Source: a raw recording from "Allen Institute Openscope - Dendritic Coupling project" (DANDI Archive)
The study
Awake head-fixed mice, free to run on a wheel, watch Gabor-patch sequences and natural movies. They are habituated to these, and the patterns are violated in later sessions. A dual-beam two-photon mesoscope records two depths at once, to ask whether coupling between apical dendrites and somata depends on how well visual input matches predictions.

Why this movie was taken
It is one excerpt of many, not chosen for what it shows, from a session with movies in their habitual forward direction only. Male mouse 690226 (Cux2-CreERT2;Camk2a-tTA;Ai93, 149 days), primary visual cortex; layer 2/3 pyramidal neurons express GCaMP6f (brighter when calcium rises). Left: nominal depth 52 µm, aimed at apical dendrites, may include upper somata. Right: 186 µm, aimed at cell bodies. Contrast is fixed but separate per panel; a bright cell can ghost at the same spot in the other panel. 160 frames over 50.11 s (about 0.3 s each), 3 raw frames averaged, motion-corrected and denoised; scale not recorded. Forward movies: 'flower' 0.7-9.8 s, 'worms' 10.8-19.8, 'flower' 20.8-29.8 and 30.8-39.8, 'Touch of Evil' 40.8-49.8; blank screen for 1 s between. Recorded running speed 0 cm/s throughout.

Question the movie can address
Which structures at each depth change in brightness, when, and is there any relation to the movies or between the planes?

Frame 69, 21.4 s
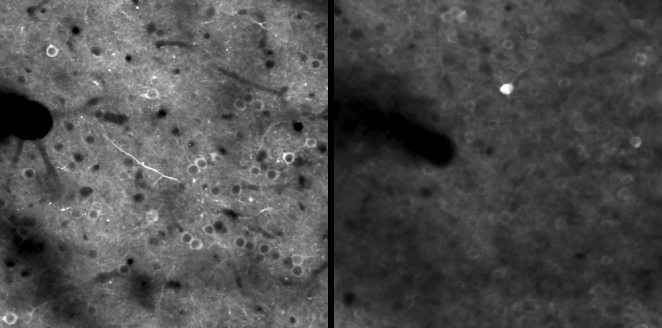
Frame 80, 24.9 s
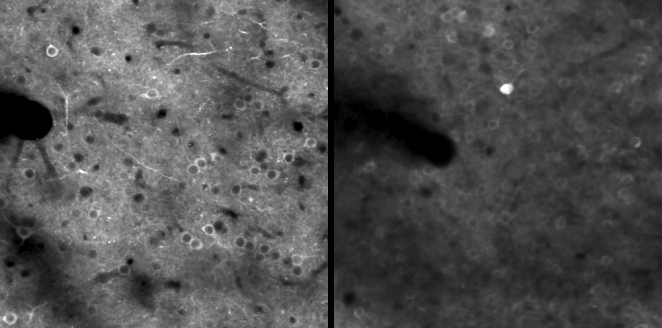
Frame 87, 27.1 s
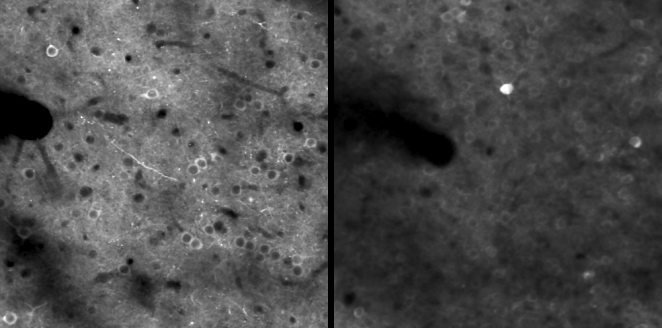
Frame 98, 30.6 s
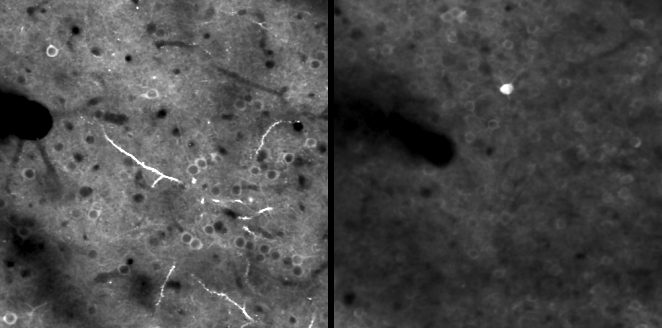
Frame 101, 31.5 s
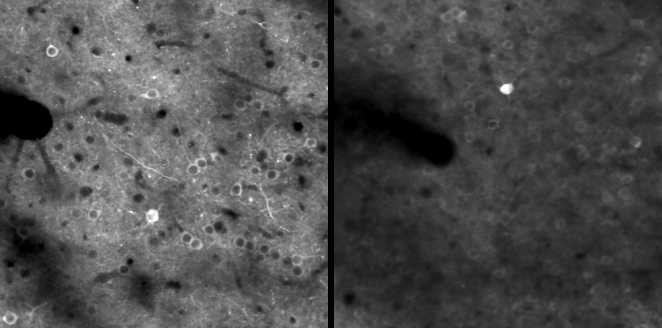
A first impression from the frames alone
A widespread dendritic set repeatedly starts loading around the blank, sometimes before the next movie begins. Seen: the strongest events begin near 1.3, 11.3, 19.5, 30.3 and 40.7 s, while movies start at 0.7, 10.8, 20.8, 30.8 and 40.8 s. The start therefore moves from about 0.5 s after onset in the first two cycles to at or before onset in the next three. A small rise at 50.1 s again falls in a blank, where the recording ends. Running speed stays at zero. Inference: a signal that anticipates the next movie, an arousal change when the screen blanks, or an intrinsic rhythm of about 10 s that happens to match the movie cycle. Mid-movie events (13.9, 23.0, 27.1, 37.8, 44.1, 49.2 s) argue against a pure timing signal. Five cycles are too few to separate these.

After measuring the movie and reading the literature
One V1 neuron brightens near movie breaks
What looked like a widespread set of dendrites is mostly one superficial nerve cell that brightened around all the breaks between movies in a 50-second excerpt, but a test that allows for having picked this cell out of twenty finds no more than chance would give.

The first reader's timings are right. A long dendrite, its side branch, a curved dendrite and beaded segments in the shallow plane brighten together in 5 of 5 movie cycles, with rises from 1.26, 11.35, 19.54, 30.26 and 40.66 s and a small one in the last frame. Mid-movie events are real too. The result does not depend on which event defines the mask, nor on motion or repeated frames.

The structure needs correcting. The pieces converge on a blurred soma in the same plane, and nothing in the deep plane follows them. It is mostly one superficial layer 2 neuron, seen just above its cell body. The lower-right dendrites are partly independent. The same tree appears in a recording six days earlier, overlapping far better than mirrored controls.

Is it tied to the break? The test that matters goes against it: among 20 shallow components, chance shifts produce as strong a best case with probability 0.81 by share of activity and 0.29 by cycles hit. Taken alone, the cell is suggestive: events in 6 of 6 windows, the only component reaching 5 under strict detection, four largest bursts within 1.8 s of phase (random p 0.024), shuffle p 0.011, and no such clustering in the recording without movies. Circular shifts of this one cell give 0.04-0.14. No movie-viewing recording shows population-wide locking to the blank (0 of 5).

Anticipation is not shown. Three of five rises precede the movie and two follow, from -1.26 to +0.56 s. Because movie and blank lengths are fixed, 'before the next' and 'after the last' cannot be told apart. Averaging of three frames and the authors' denoising could shift the earliest onset by a fraction of a second.

An intrinsic 10 s rhythm is disfavoured by irregular bursts in the Gabor recording. The neuron was also silent through its 9.9 s of blank, but it has quiet gaps of 11 s without blank, so that says little about a liking for blank screens.

The nearest paper, PMC10849505, reports layer 2/3 cells active early in a gray gap and others ramping toward its end, before any training; PMC12094227 warns that ramps after an offset can mimic omission responses. I found no paper for this dataset.

Seen: one neuron, its tree and its timing in one 50 s excerpt. Untested: the cause. My reading (inference, about 60%) is chance alignment of an irregularly bursting cell, with visual onset or offset drive the main rival. The whole session, with pupil data if recorded, would settle it.

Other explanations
1. Drive by movie offset or onset (about 23%). For: the clustering above; onsets +0.46 and +0.86 s after blank start and +0.55 s after movie start twice. Against: latencies span about -0.3 to +1.6 s from blank start.
2. Arousal or eye movement at screen changes (about 8%). No pupil data; no shared brightening. Untested.
3. Anticipation of the next movie (about 5%). For: 3 of 5 rises precede it. Against: 2 of 5 follow it; lead varies by 1.8 s; at least 6 mid-movie events. Fixed lengths make it inseparable from a response to the previous offset.
4. Intrinsic 10 s rhythm (about 2%). Against: irregular bursts in the other recording (10 s vector 0.34 against 0.68); one 50 s clip, so weak.
5. Preference for a blank screen (about 2%). Against: silent for its 9.9 s of blank in the other recording. This is weak: the neuron has quiet gaps of 11.0 and 11.3 s there without blank, and 9.8 s here.
6. Deep-plane crosstalk. Against: no deep site correlates above 0.11.
7. Processing. The frames average 3 raw frames after the authors' denoising, whose method I could not read; either could blur or advance an onset by a fraction of a second, which matters for 19.54 s. It would not create whole-tree bursts. A 50 s excerpt of a long session can by itself produce a chance alignment, and this was not excluded.

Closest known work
Nearest: PMC10849505 (passages opened). V1 layer 2/3 calcium imaging; in an 800 ms gray gap one group fires about 300 ms after gray onset and another ramps toward the next sequence, already before training. Same: area, layer, short gap. Differs: many cells and trials. Left as new: at most one identified neuron, with soma and tree, over five cycles; not established.
PMC12094227 (passages opened): visual areas ramp from the previous offset, so apparent omission responses can be spurious. Differs: spikes, task.
PMC7043888 (passages opened): ramping between familiar images in VIP cells, rare in excitatory cells. Differs: task, cell class.
PMC8397750 (passages opened): sparse episodic V1 responses to repeated movies, including Touch of Evil. Differs: 5 s gray, responses within the movie.
PMC6974354 (abstract only): tuft-wide transients coupled to somata in V1 layer 5. Differs: layer.
PMC10860604 (passages opened): sister project, does not address this.

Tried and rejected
The phase-vector count in a check counted frames, not events, so nearly every component looked locked; discarded and redone. The interval shuffle there is too loose (12 of 22 pass), so I replaced it with a family-wise circular shift. My first draft used the silence in blank as real evidence against a blank preference; the neuron has equally long gaps without blank, so this is now called weak. No deep soma was found. The flower presentations showed no repeated mid-movie time by eye, not a formal test. A check failed on an import.

